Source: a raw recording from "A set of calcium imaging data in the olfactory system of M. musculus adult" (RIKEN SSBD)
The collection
In vivo two-photon GCaMP imaging of the adult mouse olfactory system (sensory neurons, their axon terminals in glomeruli, and mitral/tufted cells), made to compare activity during nasal airflow and during odors at several dilutions. This is one recording of many, not chosen for what it shows.

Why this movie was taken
It is a benzaldehyde 1:100 trial with periodic airflow (about one artificial sniff per 0.6 s); the series also has valeraldehyde and continuous-airflow trials. Odor, dilution and airflow are inferred from file labels. The cells are mitral/tufted, probably dendrites in glomeruli (inferred); GCaMP variant not recorded. Both panels show the same 509 x 24 µm strip (0.66 µm per pixel, enlarged 3x). Top: fluorescence, gray. Bottom: dF/F against the 47-52 s mean, 4 µm blur: black no change, red +30%, yellow +80%, white +150% or more, blue -25%, cyan -50%. Frames are 0.106 s apart, each a mean of 3 scans, covering 47.0-68.8 s of a 76 s recording. Odor onset, about 54 s, is inferred; offset is unknown. No motion or bleaching correction; detector offset not subtracted.

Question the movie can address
Does mitral/tufted calcium signal change across this period, where along the strip, and with what timing relative to the sniff cycle and the inferred odor onset?

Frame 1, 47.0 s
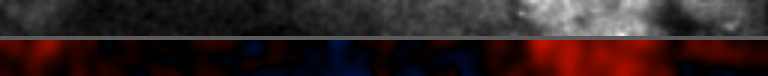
The strip crosses the olfactory bulb's input layer, probably through several glomeruli. In each glomerulus, axons of sensory neurons that share one odorant receptor release glutamate onto the apical dendritic tufts of mitral and tufted cells. These output neurons carry the signal to the cortex, while periglomerular and granule cells shape it by inhibition. GCaMP brightens as calcium enters during synaptic drive and spiking, and it fades more slowly than the spikes themselves. Airflow matters even without odor: rhythmic air movement drives sensory neurons, at least partly through mechanosensation (PMC7378796), so each artificial sniff can itself deliver a pulse of input. The trial asks what benzaldehyde adds to, or takes from, that rhythm.

The system is now in airflow alone, about 7 s before the inferred odor onset, yet it is not silent. The brightest patch, roughly 90 µm across and so about the size of one glomerulus, sits about 17% above its own baseline mean, probably an underestimate because the detector offset remains in the signal. A weaker rise, about 8%, appears at the far end of the strip, and the dim tissue between stays near baseline. This patchiness suggests that one group of dendrites is caught in a high phase of sniff-locked activity. Spontaneous bursting or tissue motion could look the same in a single frame; repetition every 0.6 s would favour the sniff.

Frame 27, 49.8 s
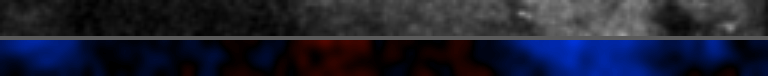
The mitral/tufted dendrites follow the airflow rhythm rather than holding steady activity. Calcium in the brightest glomerulus-sized patch peaks 11-18% above its mean at 47.6, 48.2, 48.8 and 49.4 s and sinks 16-19% below it at 47.3, 47.9, 48.5, 49.1 and 49.7 s, one cycle per 0.6 s. This matches the artificial sniff and supports sniff-locked drive. In a companion trial of the same strip under continuous airflow, the dendrites show no such rhythm before odor, which supports the pulsed air as its source. Because the baseline averages over these same cycles, the lows need not mean inhibition; they may simply be calcium clearing between input pulses.

The far-end patch, over 300 µm away, rises and falls in step by about 10%, as expected if one airflow pulse drives both. The tissue between swings by only 2-3%: the half beside the bright patch keeps nearly in step, while the more distant half runs about 0.1 s late, perhaps a later sniff preference in weakly driven dendrites. Fixed borders and bright puncta argue against sideways motion; axial motion remains possible. All this precedes the inferred odor onset.

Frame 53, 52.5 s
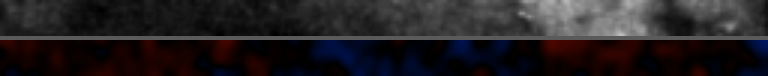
The mitral/tufted dendrites keep following airflow with no sign yet of an odor response. In the brightest glomerulus, calcium peaks 16-19% above baseline at 50.0, 50.6, 51.2, 51.8 and 52.4 s, with lows of 15-19% below at 50.3, 50.9, 51.5 and 52.1 s; by 52.5 s it is falling back through baseline. Every sniff therefore produces one pulse of nearly constant size, so the drive shows little adaptation to repeated air puffs. Rise and fall are almost equal, about 0.28 s and 0.32 s. So smooth a swing suggests that input spread over the sniff, filtered by calcium buffering and the indicator, shapes the signal more than a single sharp volley does.

The far-end patch and the neighbour just beyond the bright glomerulus each follow by about 10%, with no measurable lag, supporting shared drive. The tissue beside the bright glomerulus follows by only 2-3%, and the more distant tissue trails by about 0.1 s, a small but repeated difference in sniff timing.

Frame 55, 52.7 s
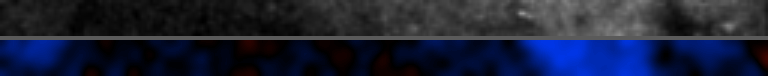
The mitral/tufted dendrites are in the falling phase of an airflow cycle, as synchronous input ends and calcium is cleared. In the brightest glomerulus, calcium drops from about 3% above baseline at 52.5 s to 13% below it 0.1 s later, then more slowly to about 19% below by 52.7 s. Together with the low at 52.1 s, this brackets a single high within 0.6 s, one sniff.

The far-end patch and the neighbour beyond the bright glomerulus fall with it to about 9% below, and the tissue between dips by only 1-4%, as expected from shared nasal drive. The decelerating fall fits GCaMP decay as spiking stops, but it is quick; inhibition from periglomerular or granule cells may help end the spiking. The bright puncta stay put, so sideways motion is unlikely, though axial motion in time with airflow could contribute. This still precedes the inferred odor onset.

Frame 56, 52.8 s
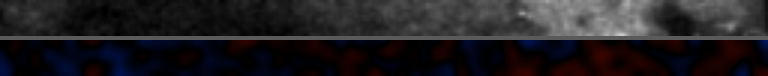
The mitral/tufted dendrites begin the next airflow cycle, as a new pulse of sensory input probably reaches their tufts and calcium re-enters. In the brightest glomerulus, calcium recovers from about 19% below baseline to just above it within 0.1 s, the steepest part of a rise that takes nearly 0.3 s in earlier cycles. It follows the previous low, at 52.1 s, by one sniff, so it continues the 0.6 s rhythm. Near-simultaneous recovery across the glomerulus fits sister dendrites sharing one input, with electrical coupling possibly helping to synchronize them.

The neighbour beyond also moves from about 9% below to slightly above baseline. The far-end patch recovers from 9% to 1% below, about the same fraction of its own smaller swing, so it shows no delay and shared airflow drive remains the simplest reading. The bright puncta hold position, but airflow-locked axial motion is not excluded. This remains before the inferred odor onset, so it needs no benzaldehyde response.

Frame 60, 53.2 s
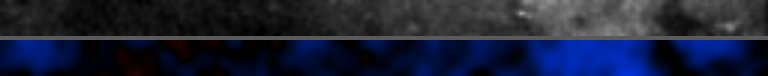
The mitral/tufted dendrites complete one whole airflow cycle: a brief common drive loads them with calcium, then calcium clears as the drive ends. Calcium in the brightest glomerulus rises from baseline at 52.8 s to about 12% above it at 52.9 s, holds for a further 0.1 s, returns to baseline by 53.1 s and is about 16% below by 53.2 s. Low-to-low time is about 0.6 s, one sniff. Rise and fall are similar in length, roughly 0.3 s each, as in earlier cycles. So quick a fall suggests that spiking stops promptly, perhaps helped by inhibition.

The far-end patch peaks with it, without measurable lag. The dim tissue follows weakly. The punctum at the glomerular border stays bright and in place through the fall, which argues against gross motion; slight axial movement remains possible. This still precedes the inferred odor onset.

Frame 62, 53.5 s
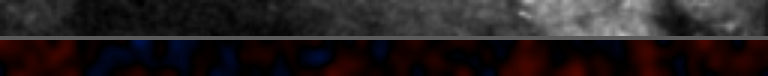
The mitral/tufted dendrites finish clearing calcium and are then driven again by what is probably the next airflow pulse. In the brightest glomerulus, calcium bottoms out at about 17% below baseline at 53.3 s, then returns to just above baseline within 0.1 s. This repeats the abrupt recovery seen at 52.8 s, one sniff earlier, and again fits sniff locking. The fall from the 53.0 s peak takes about 0.3 s, hardly longer than the rise, so entry and clearance are similarly paced and give little sign of a slow calcium tail.

The far-end patch recovers just as fast, to about 4% above baseline, and the neighbour beyond rises with it, while the tissue between stays near baseline. The steady border puncta argue against sideways motion, though not axial motion. Nothing yet exceeds the airflow rhythm, as expected just before the inferred odor onset.

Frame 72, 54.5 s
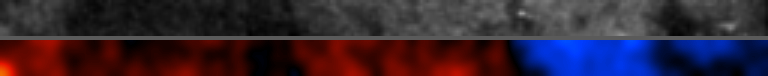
The mitral/tufted population stops moving together, which is probably the first sign of benzaldehyde. Airflow still paces the brightest glomerulus through two more peaks: about 15% above baseline at 53.6 s, 19% below at 53.9 s, 9% above at 54.2 s and falling by 54.3 s. By 54.5 s its calcium is about 21% below baseline, and the neighbour beyond is low with it, while the previously weak tissue between rises by about 5-18%, most in the half beside the bright glomerulus. The far-end patch, which already stops short of its usual low at 54.4 s, rises to 15% instead of dipping in step, and to about 50% at its outermost edge.

Odor-tuned sensory axons are probably now exciting those dendrites. The low in the bright glomerulus comes when a sniff trough is due and is only slightly deeper than before, so inhibition from odor-driven neighbours, through periglomerular or short-axon cells, is possible but unproven; a missing next peak would support it. The change of sign at the glomerular border, with puncta in place, argues against a brightness drift or sideways motion, and the timing fits the inferred onset.

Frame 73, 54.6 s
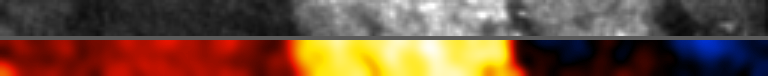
Benzaldehyde now probably drives a strong synchronous burst in one set of mitral/tufted dendrites. The half of the in-between tissue beside the formerly brightest glomerulus jumps from about 10% above baseline to roughly 90-110% within 0.1 s, and outshines that glomerulus in raw fluorescence. Its sharp borders, about 145 µm apart, suggest one large glomerulus or two adjacent ones whose sensory axons are well tuned to the odor. The rest of the in-between tissue rises only about 20%, so I was wrong to treat it as one unit.

The formerly brightest glomerulus recovers from about 21% below baseline to near baseline on its usual sniff schedule, so the same airflow pulse probably delivers the odor. Its last low therefore needs no inhibition, though whether it reaches a full peak is still open. The neighbour beyond stays about 12% below baseline when it should be recovering too, while the far-end patch holds its rise at about 17%. Such a bounded surge is hard to explain by tissue motion.

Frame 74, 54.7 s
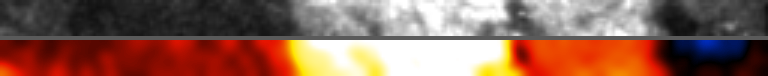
Benzaldehyde now probably recruits a second glomerulus. Calcium in the formerly brightest glomerulus rises from near baseline to about 43% above it within 0.1 s, far beyond the airflow peaks of 10-20% seen earlier. Its peak is therefore not missing, so the inhibition I considered at 54.5 s loses support. The rise keeps to the usual sniff phase, as expected if odor adds to airflow drive. It trails the strongly driven tissue by about 0.1 s, perhaps because its receptor binds benzaldehyde less well and its sensory neurons reach threshold later.

In the strongly driven tissue, calcium climbs further, to at least 150% above baseline over much of its width, where the scale no longer shows the true peak. A gap between the two rises only about 26%, supporting distinct glomeruli. The neighbour's core has begun to rise with the sniff, but only from 12% to 7% below baseline when it would normally be above it. Lateral inhibition could hold it down; a loss of its own excitation could look the same.

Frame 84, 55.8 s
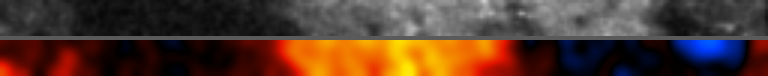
Benzaldehyde's first response is a pair of sniff-paced pulses on a falling envelope, so airflow still gates the odor's input. In the formerly brightest glomerulus, calcium reaches about 80% above baseline at 54.9 s, dips to 53% at 55.1 s, peaks again at 66% at 55.4 s and then drops to baseline by 55.8 s, when a sniff trough is due.

The strongly driven tissue pulses with it, from beyond 150% at 54.8 s to about 110% at 55.1 s, back to nearly 120% at 55.4 s and down to 55% at 55.8 s. It never returns to baseline, so either drive continues through the trough or calcium carries over. The weak tissue fades to about 3%. The far end also cycles, but its peaks at 55.2 and 55.8 s now come about 0.15 s before those expected from its airflow rhythm, as if odor makes its dendrites fire earlier in the sniff.

The neighbour's core keeps pulsing on the original schedule, from 1-4% below baseline at 54.8 and 55.4 s to 11-17% below at 55.1 and 55.8 s. Its mean has dropped and its swing has roughly halved, while its airflow input persists. That pattern fits lateral inhibition, which in other recordings reaches a mitral or tufted cell from only a few scattered glomeruli (PMC6367436).

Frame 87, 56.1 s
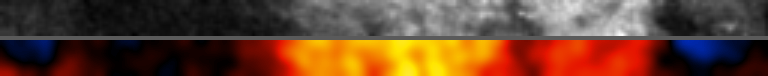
The next airflow pulse probably re-excites the odor-responsive mitral/tufted dendrites. In the formerly brightest glomerulus, calcium climbs from baseline at 55.8 s to about 7% above it one frame later, then to about 31% by 56.1 s. This recovery starts four sniff periods after the 53.3 s trough, which strengthens the case that airflow still gates input during odor. The swing so far is no larger than in airflow alone but starts from a higher floor, so odor may be adding residual calcium. The response is below the 54.9 s peak, possibly through adaptation, though it may still be rising.

The strongly driven tissue dips faintly, then regains about 10% to reach roughly 60-70%: weaker modulation riding on sustained calcium. The gap between the two glomeruli again rises less. The neighbour's core joins the pulse, from 17% below baseline to 6% below at 56.0 s, so its airflow input reaches it while its mean stays depressed, compatible with lateral inhibition. The far end instead falls from 12% above baseline to about 1%, because its earlier-timed pulse is already ending.

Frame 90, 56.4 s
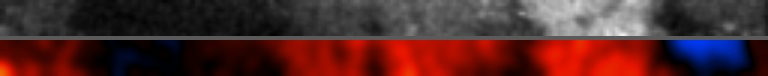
The strongly driven glomerulus loses most of its drive, while airflow re-excites the others. In the strongly driven tissue, calcium falls steadily from about 60-70% above baseline to about 20% within 0.3 s and is still falling at 56.4 s, after the other glomerulus has turned upward. So quick a loss means the earlier high level probably needed ongoing input, and I was wrong to credit it mainly to calcium carried over. Sensory adaptation, inhibition or a later sniff phase could end that input. Odor offset is unlikely, since in companion trials of the same strip odor-evoked activity lasts until about 60.5 s.

In the formerly brightest glomerulus, calcium peaks near 31% at 56.1 s, well below the first burst. It dips to about 16% at 56.3 s, one sniff after the 55.8 s low, and recovers to 27% by 56.4 s. This trough stays above baseline, as if some odor drive persists between sniffs. The far end rises as well, to 13%, slightly ahead of its airflow-only timing.

The neighbour's core falls to 18% below baseline at 56.3 s and has just begun to recover, in step with this glomerulus. Its depressed mean with a preserved sniff pulse favours lateral inhibition; its unchanged fine structure argues against local axial motion.

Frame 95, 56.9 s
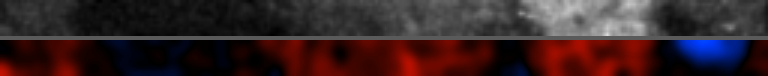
Benzaldehyde probably still boosts airflow-paced input. The formerly brightest glomerulus completes a full cycle: calcium climbs from about 27% above baseline to 60% by 56.6 s, then falls to about 15% by 56.9 s, one sniff after the 56.3 s trough. That peak far exceeds the airflow-only peaks, arguing against odor offset, and its return after the smaller 56.1 s peak argues against steady adaptation here. Sniff-to-sniff variation in drive or inhibition is more likely.

The formerly strongly driven tissue makes one small pulse, from about 20% to 30% near 56.7 s, then sinks to about 10%, so it has lost most of its drive while weak sniff modulation remains.

The neighbour's core follows this sniff too, rising from about 16% below baseline to 6% below before sinking again. Inhibition that lowers its mean without blocking airflow input would fit.

The far end peaks near 56.4 s and is already about 7% below baseline at 56.8 s, before recovering. It runs about 0.1 s ahead of its airflow-only timing, while the core keeps the original one, so odor has probably advanced the far end's sniff phase. Mitral cells in other work also shift earlier in the sniff when odor excites them (PMC7378796).

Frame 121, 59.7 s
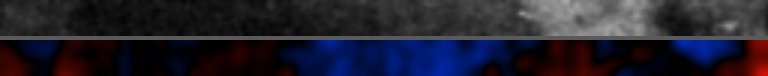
The odor response is adapting unevenly, and the two activated glomeruli diverge. In the formerly strongly driven tissue, calcium slides from about 10% above baseline to slightly below by 57.7 s, then settles about 10% below through 59.7 s. This persistent deficit suggests suppression after the burst, through local inhibition, calcium-activated potassium currents or weaker sensory input. Its confinement argues against general bleaching, though not local axial motion.

The formerly brightest glomerulus becomes irregular. It peaks at 20, 25 and 34% at 57.2, 57.9 and 58.5 s, then almost misses the pulse near 59.0 s and reaches only about 4% at 59.7 s. Its lows are equally uneven: 14% below baseline at 57.5 s, 6% above at 58.1 s and 19% below at 59.4 s. Since the other dendrites keep a regular 0.6 s beat, its variable response more likely reflects changing local excitability or inhibition than a faltering airflow. Odor offset is not the likely cause, because companion trials stay odor-modulated to about 60.5 s.

The neighbour's core continues small regular pulses, about 8% below baseline at their peaks and 17% below at their troughs. The far end pulses by about 9% and still leads its airflow-only timing by nearly 0.1 s, so its shifted sniff phase has lasted over many cycles.

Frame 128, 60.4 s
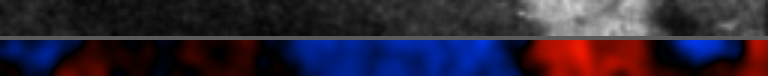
The formerly brightest glomerulus recovers one more pulse, but late relative to the sniff. Its calcium reaches only about 4% above baseline at 59.8 s, falls to 11% below at 60.0 s, then climbs slowly across the whole glomerulus to about 20% by 60.4 s. The size lies within the airflow-only range. The timing does not: an airflow peak was due near 60.2 s, when the neighbour's core peaked as usual, so this glomerulus is still rising about 0.2-0.3 s later. Its dendrites may be escaping local inhibition late in the sniff, or responding to a change in odor drive.

The formerly strongly driven tissue stays about 10-14% low with almost no sniff modulation, so its post-burst suppression, or loss of input, persists.

The far end peaks at 12% at 60.1 s and is about 6% below baseline by 60.4 s, still slightly ahead of its airflow-only timing. The neighbour's core moves from 18% below at 59.9 s to 7% below at 60.1 s and 12% below at 60.4 s, a normal small sniff pulse around its lowered mean. It therefore runs out of step with this glomerulus, mainly because the latter's own pulse is late.

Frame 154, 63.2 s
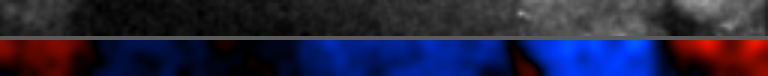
The network switches state between 60.5 and 61 s, probably because benzaldehyde ends. The neighbour's core, held about 12% below baseline for six seconds, jumps from 12% below to 18% above within about 0.35 s, then pulses between roughly 5% below and 17-19% above on every sniff. The far end misses one pulse, staying below baseline from 60.4 to 61.2 s, then resumes 10% pulses at its original airflow-only timing, without the odor-period lead. Activity at its outer edge returns to baseline. Companion trials of the same strip lose their odor-evoked activity at the same moment, about 6 s after onset, which supports odor offset.

The formerly brightest glomerulus instead falls silent. From 21% above baseline at 60.5 s its calcium drops to 15% below by 61.0 s and then stays 20-30% below. Its airflow pulse shrinks from about 17% to 2-3% but keeps the original phase. Local inhibition, adaptation of its sensory axons, or an intrinsic after-hyperpolarization could explain this; airflow has not stopped.

The core's release fits lifted lateral inhibition. Its fine structure is unchanged, and the same core is also held down by benzaldehyde, but not by valeraldehyde, in companion trials, which makes axial motion a weaker explanation. The formerly strongly driven tissue stays about 11-15% low.

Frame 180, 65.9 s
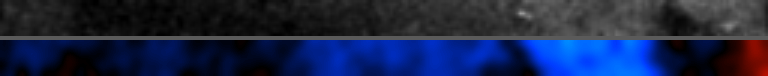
The airflow drive continues while the formerly brightest glomerulus stays suppressed. Its calcium remains about 25-33% below baseline, with only small swings: slightly shallower at 63.2 and 65.0 s, when the far end and the neighbour's core are high, and deeper at 64.1 and 65.9 s, when they are low. Over several cycles this remnant pulse is 2-3%, against about 17% before odor, and keeps the same sniff phase. Scattered light from active neighbours could contribute to so small a signal. Inhibition of its mitral/tufted cells or weakened release from its sensory axons would fit; this recording cannot separate them.

The far end and neighbour's core pulse together every 0.6 s, to about 10% and 12-19% above baseline, with lows of 6-9% and 2-6% below. The core's pulses are at least as large as before odor, as expected if lateral inhibition has lifted, though axial motion is not fully excluded. The formerly strongly driven tissue stays about 11-16% low, with only a 1% ripple in time with the sniff.

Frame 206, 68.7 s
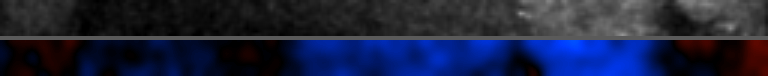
The formerly brightest glomerulus remains nearly uncoupled from airflow while other mitral/tufted dendrites keep pulsing. Its calcium stays about 21-30% below baseline, slightly shallower by 68.7 s, and shows no clear rise at 67.3 s when the far end and the neighbour's core peak. Its sniff-locked component is now about 1%, close to the limit of detection. The level lies several percent below its airflow-only troughs of 17-19%, so losing each sniff's calcium pulse explains most, but not all, of the deficit. Inhibition or weaker sensory release could remove that pulse. In another study, weaker glomerular responses after prolonged odor reflected adaptation of the sensory neurons rather than of their synapse (PMC4585128), so a peripheral cause is plausible.

The far end and neighbour's core reach about 12-14% at 67.4 s, fall 5% below baseline by 67.7 s, and peak again at 67.9 and 68.5 s; at 68.7 s they are already falling. The cycle is still 0.6 s and keeps the pre-odor phase, so airflow has not stopped. The tissue beyond the neighbour's core stays about 10% raised, perhaps through sustained activity or slow drift. The formerly strongly driven tissue remains about 11-15% low. The post-odor change is thus long-lasting and selective by glomerulus.

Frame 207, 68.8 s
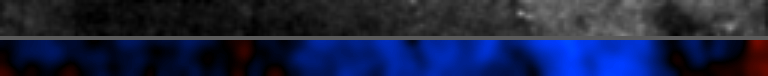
The mitral/tufted dendrites that still follow airflow enter the falling phase of another sniff, probably as sensory input ends and calcium clears. Calcium in the far end and the neighbour's core slips from 2-3% above baseline to 4-5% below within one frame. The two lie more than 300 µm apart and fall together, as in every preceding cycle and as shared nasal drive predicts. The next low is due near 68.9 s.

The formerly brightest glomerulus stays about 22% below baseline, and the formerly strongly driven tissue 11-15% below, so neither shows renewed drive. The tissue beyond the neighbour's core remains about 10% raised. The movie therefore ends with airflow still pacing some dendrites while both benzaldehyde-responsive glomeruli remain low. Inhibition, weaker sensory release or, less likely, slow axial drift could sustain that deficit; this recording cannot separate them.

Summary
In each glomerulus, sensory axons sharing one odorant receptor excite mitral/tufted dendrites, local interneurons restrain them, and GCaMP reports the resulting calcium. Before the inferred odor onset, airflow alone paced the brightest glomerulus. Its calcium swung from about 17% above to 18% below baseline every 0.6 s, and the far end, over 300 µm away, and the neighbour's core kept step with swings of about 10%. Companion trials under continuous airflow lack this rhythm.

From 54.5 s, probably with benzaldehyde, the common rhythm broke up. A neighbouring region, weakly active until then, surged to at least 150% by 54.7 s. The formerly brightest glomerulus reached about 80% at 54.9 s and kept pulsing with sniffs, to 60% at 56.6 s, then irregularly. The strongly driven region lost most of its drive by 56.4 s and lay about 10% below baseline from 59 s. The neighbour's core sank about 12% but kept a half-sized sniff pulse, and the far end pulsed about 0.1 s earlier in the sniff. At 60.5-61 s, probably at odor offset, the core was released, the far end regained its original timing, and the formerly brightest glomerulus fell to 20-33% below baseline, nearly losing its airflow pulse.

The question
Largely answered for where and when, not for cause. Sniff-locked cycling has a 0.60 s period and a nearly symmetric rise and fall. The odor-associated change begins at 54.5 s, about 0.5 s after the inferred onset. The strongly driven region leads the formerly brightest glomerulus by about 0.1 s at half-rise. During odor the core stays near its original sniff phase while the far end is advanced. The joint switch at 60.5-61 s, which matches the end of odor-evoked activity in four companion trials, suggests an odor period of about 6 s. Airflow and odor timing were not recorded, so absolute latency and inhalation phase remain unknown, and one trial at this odor and airflow cannot exclude drift or axial motion for the slow changes.

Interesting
1. The formerly brightest glomerulus almost loses its airflow pulse after odor (about 17% before, 1-3% after), while the far end and the neighbour's core still cycle at full size. Lasting inhibition or weaker sensory release could cause this. The lasting deficit is clear, its cause is not. Image sensory terminals and mitral/tufted dendrites together, with a motion reference, and block GABA receptors locally.

2. The neighbour's core is held down throughout the odor period yet still pulses with each sniff, then jumps to about 18% above baseline within 0.35 s at 60.5-60.8 s. Lateral inhibition and its release could explain this. Confidence is moderate: the core is also suppressed by benzaldehyde under continuous airflow but not by valeraldehyde, and its fine structure does not change, yet inhibition itself is not measured. Activate single glomeruli optogenetically while silencing short-axon or periglomerular cells.

3. Odor shifts timing selectively: the far end leads its airflow-only phase by about 0.1 s for six seconds, then returns to it, while the core does not advance. The strongly driven region, hardly moved by airflow, responds most to odor. Odor sensitivity, airflow coupling and sniff phase may be separate properties of a glomerulus. Confidence is moderate for the contrast, low for its generality. Repeat across dilutions and airflow strengths, with sniff timing recorded.

